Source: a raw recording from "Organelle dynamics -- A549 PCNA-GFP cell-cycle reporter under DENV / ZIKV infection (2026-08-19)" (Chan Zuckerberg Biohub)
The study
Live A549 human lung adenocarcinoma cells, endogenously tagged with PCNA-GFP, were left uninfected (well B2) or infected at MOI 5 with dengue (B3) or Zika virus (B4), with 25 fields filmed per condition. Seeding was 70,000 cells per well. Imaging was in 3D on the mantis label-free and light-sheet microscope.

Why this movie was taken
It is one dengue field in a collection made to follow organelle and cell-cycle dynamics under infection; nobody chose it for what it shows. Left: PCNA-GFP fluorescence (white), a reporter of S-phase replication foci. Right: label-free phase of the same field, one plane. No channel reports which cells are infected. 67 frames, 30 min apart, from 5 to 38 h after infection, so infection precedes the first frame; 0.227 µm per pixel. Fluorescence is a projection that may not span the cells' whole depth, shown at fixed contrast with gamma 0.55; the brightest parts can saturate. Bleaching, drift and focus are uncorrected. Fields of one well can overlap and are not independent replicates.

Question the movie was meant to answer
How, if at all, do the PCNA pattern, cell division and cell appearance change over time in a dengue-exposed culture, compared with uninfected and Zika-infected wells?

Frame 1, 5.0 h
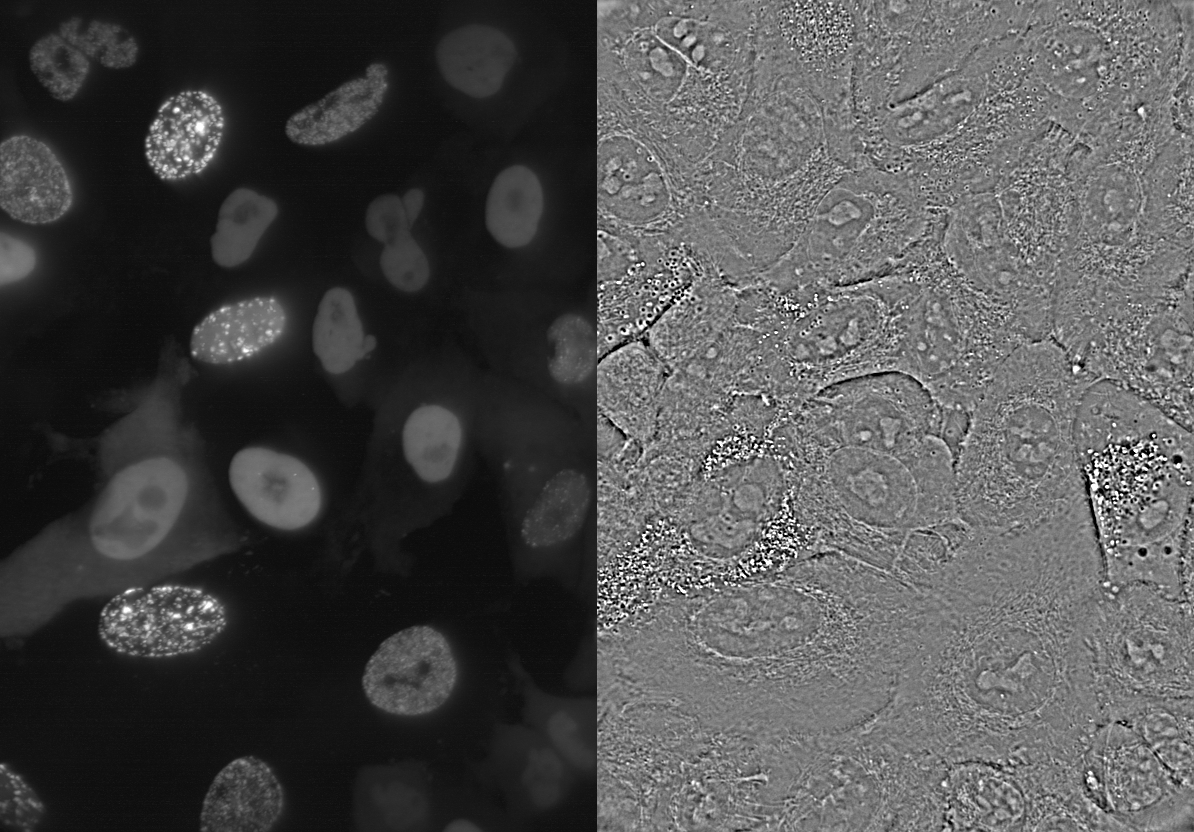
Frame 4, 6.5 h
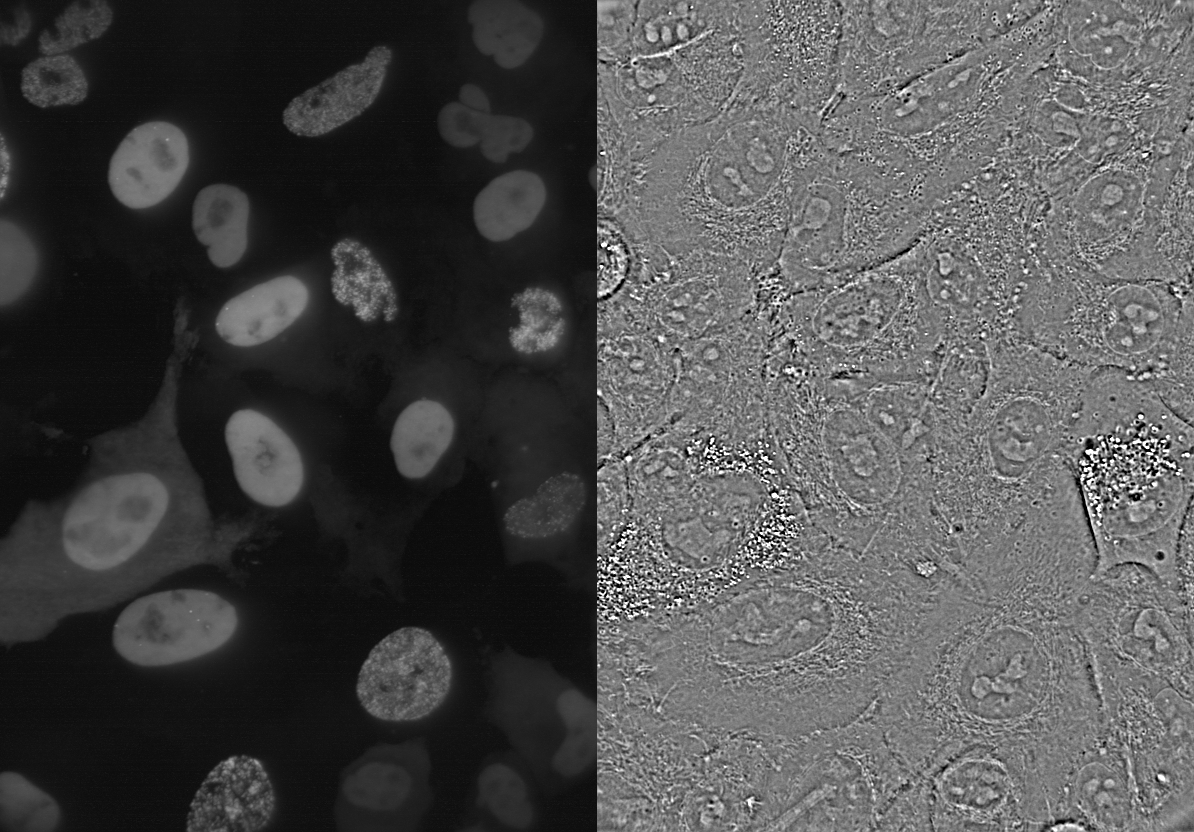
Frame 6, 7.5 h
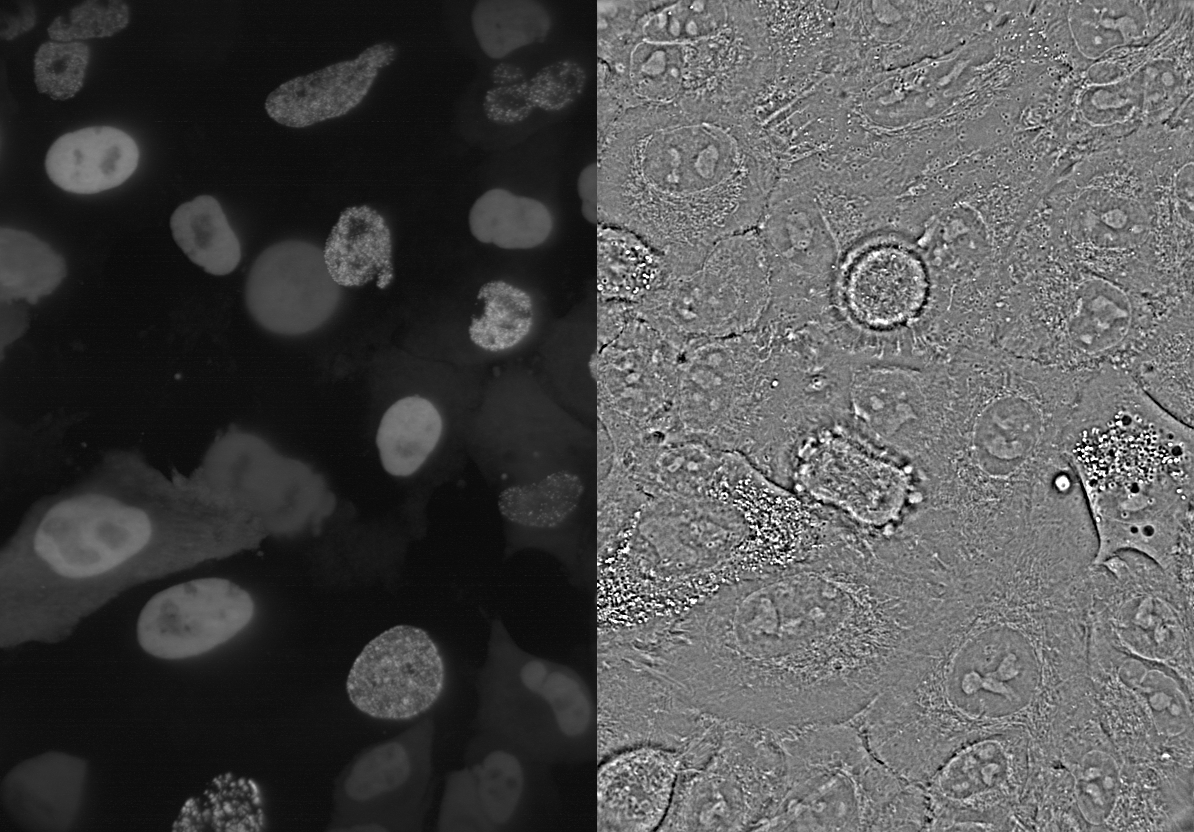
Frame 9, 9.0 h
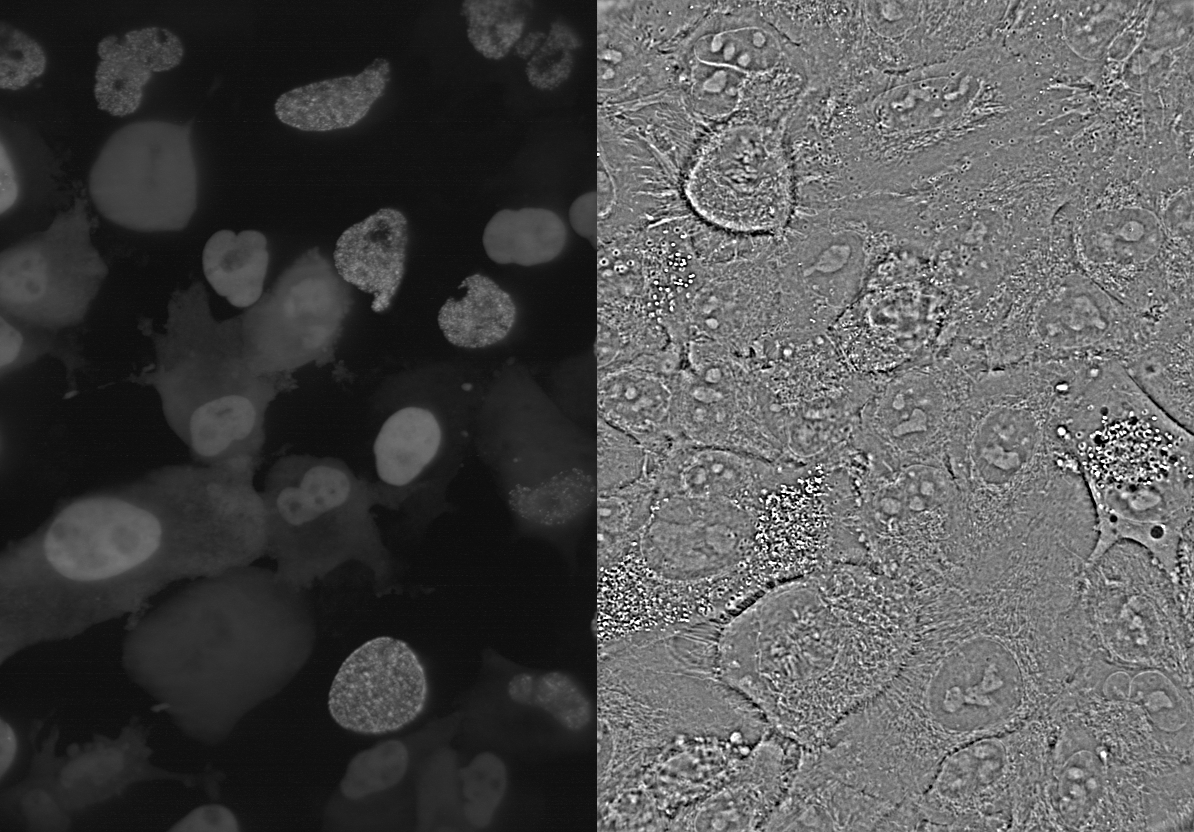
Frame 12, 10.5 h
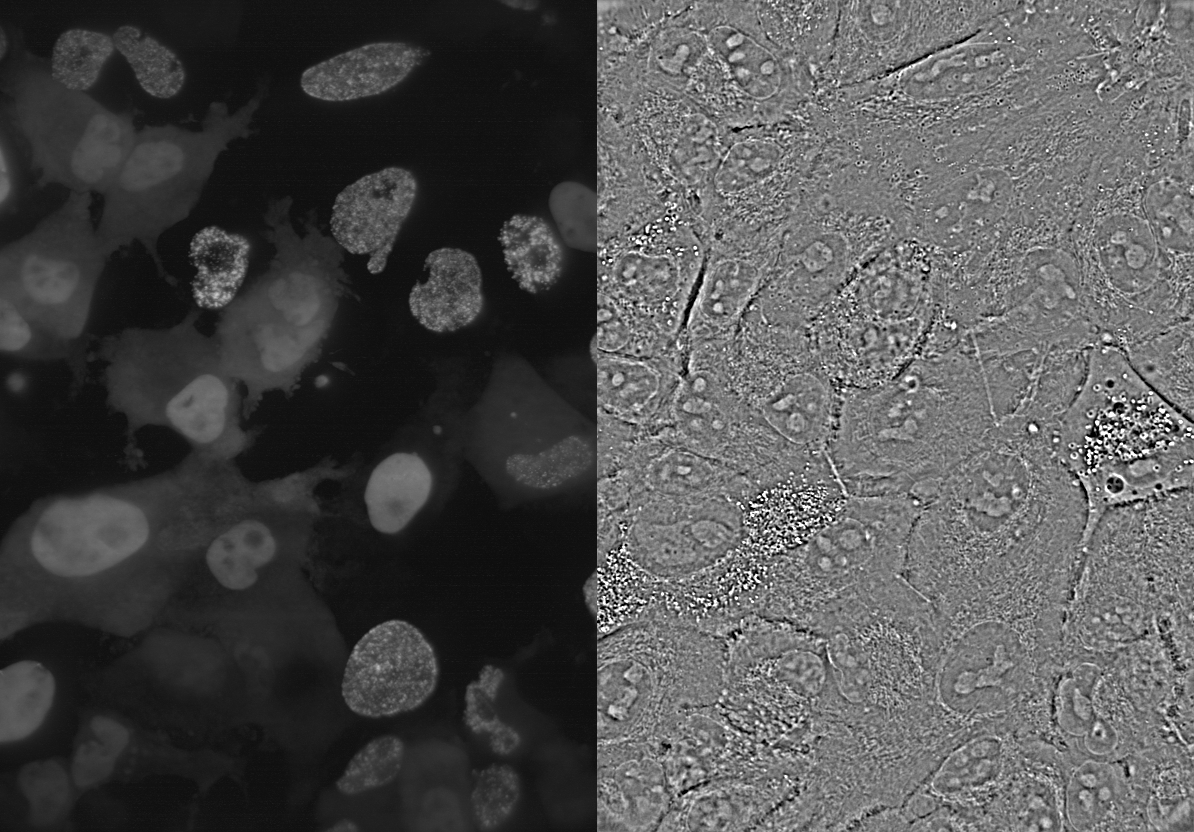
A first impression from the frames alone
PCNA-bright cells that finish S phase after about 14 h appear to stop dividing and die from a G2-like state. Frames: early in the movie, four nuclei that had cleared, or had almost cleared, their foci by 5-6.5 h round up and release PCNA by 7.5-9.0 h. Later, four nuclei clear their late-S foci and stay smooth, but none is seen to release PCNA in a normal mitosis. They collapse near 20, 22, 24 and probably 36.5 h. The lower-left and kidney-shaped nuclei also clear without a visible division, but their later fates are less certain. Knowledge: foci clearance marks the end of S phase, and checkpoint signalling can hold cells in G2. Inference: S phase is not uniformly blocked, but G2/M passage in PCNA-bright cells may fail, and it may fail before the cells die. The late PCNA-low divisions show this is not culture-wide. Numbers are small, and dengue cannot be assigned as the cause because infection is unmarked.

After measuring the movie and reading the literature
Late S-phase finishers die here, some divide elsewhere
In this dengue-exposed field none of five cells that finished copying their DNA after about 14 hours divided before dying, but three of four such cells read in two other fields of the same well did divide, so a general block before division is not shown.

The tests that would identify G2 or blame dengue, namely DNA content, mitotic-entry markers, an infection marker and blinded fates across all fields, could not be run here.

Replicating nuclei carry PCNA foci that coarsen towards the end of S phase and then vanish; at mitosis PCNA disperses (PMC5464964). On this basis the first reader's main-field description is largely right. Four of four bright nuclei divided by 9 h. After 14 h, none of five nuclei that cleared a strong late-S pattern divided: three visibly burst or collapsed 2 to 6 h later, the kidney-shaped one died within half an hour, and the large lower one disappeared after 5 h without a visible mitosis. The kidney nucleus had lost and regained its foci earlier, so loss of foci is not always the end of S.

The general claim does not hold in neighbouring fields. In D39 a nucleus that cleared at about 22 h divided at 24 h into two daughters. In D78 two that cleared at about 15 and 18.5 h rounded up 2-2.5 h later, while a third died about 4 h after clearing. Across the three dengue fields, 3 of 9 divided and 6 of 9 did not. The reader's yardstick was short: 16 uninfected divisions followed clearance by about 1.5-7.5 h, median 4 h. That list contains only completed divisions, so the log-rank values (0.048 for four main nuclei, 0.60 pooled) are indicative at most.

The simplest account is that death from about 19-20 h catches cells in any phase, including those waiting to divide. The contrary evidence is real. One D39 nucleus stayed smooth for about 11 h after a clear late-S pattern, longer than all 16 uninfected cases, though it cleared before 14 h and left the frame. Seven weak-pattern losses led directly to no division, and some of these nuclei stayed smooth for many hours. A delay in a subset therefore stays possible.

Those weak-pattern losses are the other lead. Flags cluster near 19.5-22.5 h: 16 in three dengue fields, 3 in two uninfected and none in one Zika field; three hand-read nuclei regained foci. Downsampling, the projection's limited depth and a one-frame dip in a neighbour could contribute. Collapses seen in both channels cannot be explained that way. Translation arrest in dengue-4-infected A549 cells (PMC10653888) is an untested link. Each condition is one well, and no paper accompanies the record.

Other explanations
1. True G2 delay or arrest in a subset, about 0.30. FOR: main 0 of 5; D39 nucleus (240,235), G 0.61 at f12, smooth from about f13-15 to at least f36 (about 11 h), longer than 16 of 16 uninfected intervals. AGAINST: that nucleus is n=1, cleared at about 11 h (before the claimed window), and left the frame with its fate unknown; 3 of 4 late finishers in D39 and D78 divided.
2. Loss of foci that is not S completion (stall or shutdown), about 0.30 for weak-peak losses. FOR: regained foci in the kidney, the right-edge and the D78 nucleus. AGAINST: no DNA-synthesis marker; fine foci lie near the display's resolution. It does not explain the strong-peak nuclei.
3. Phototoxicity, culture decline or a well effect, about 0.15. FOR: one well per condition; isolated deaths also occur in an uninfected field. AGAINST: uninfected fields under the same imaging remain largely healthy to 38 h.
4. Projection, focus, bleaching or tracking artefact: below 0.05 for the three collapses visible in phase and fluorescence; higher, about 0.15, for the lower nucleus's abrupt loss, since the projection may not span the cell depth. Its nucleoli also vanish from phase at f31.
Rivals can act together, so these do not sum to one.

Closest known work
Nearest opened: PMC5464964 (passages), an endogenous mRuby-PCNA reporter in which granularity peaks at the end of S and a PCNA drop marks mitosis. Same readout; no virus. What is left as new here is only the fate list of post-S nuclei in dengue-exposed A549 cells, and the uncertain weak-peak foci losses.
PMC10653888 (opened, passages): A549 cells with DENV4 or Zika; PKR-dependent eIF2alpha phosphorylation after 12 h, peaking at 24 h, translation arrest for DENV4 only. Same cell line and similar times; no PCNA or cell-cycle tracking in the passages read.
PMC12197577 (opened, passages): review of live imaging of Flaviviridae; the passages found mention infection with cell-death imaging, not PCNA.
PMC5180086 (not opened): Zika causes mitosis abnormalities and apoptosis in neural progenitors; different cells and virus.
PMC3887112 (not opened): a parvovirus prevents mitotic entry by depleting cyclin B1; a DNA virus.
PMC3966871 (not opened): proteome of dengue-2-infected A549 cells; no cell-cycle fates in the opening.
None found follows PCNA-defined S exit to division or death in dengue-infected cells, in six openly licensed searches.

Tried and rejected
- Automatic tracks and clearance list: track ends are often losses, and debris enters the list; fates were read from strips.
- Splitting clearances by prior peak: two uninfected flags at 0.40-0.41 look like ordinary late S; the remaining one is a lobed nucleus.
- Mitotic PCNA dispersal for the lower nucleus at f30-31: no rounding or daughters there; the nearby round cells come from other cells.
- S-phase fraction as evidence for a dengue-specific pause: it falls in dengue fields but also in the Zika field, and debris is included; not used.
- Log-rank p=0.048 for four main nuclei: not taken as proof.
- Saturation or bleaching: not supported.
- Not done: other dengue fields, several automatic clearances at frame edges or in clustered nuclei whose fates were not read, a D78 nucleus whose foci faded incompletely from about f34 and which did not divide by f67, blinded scoring, infection status.

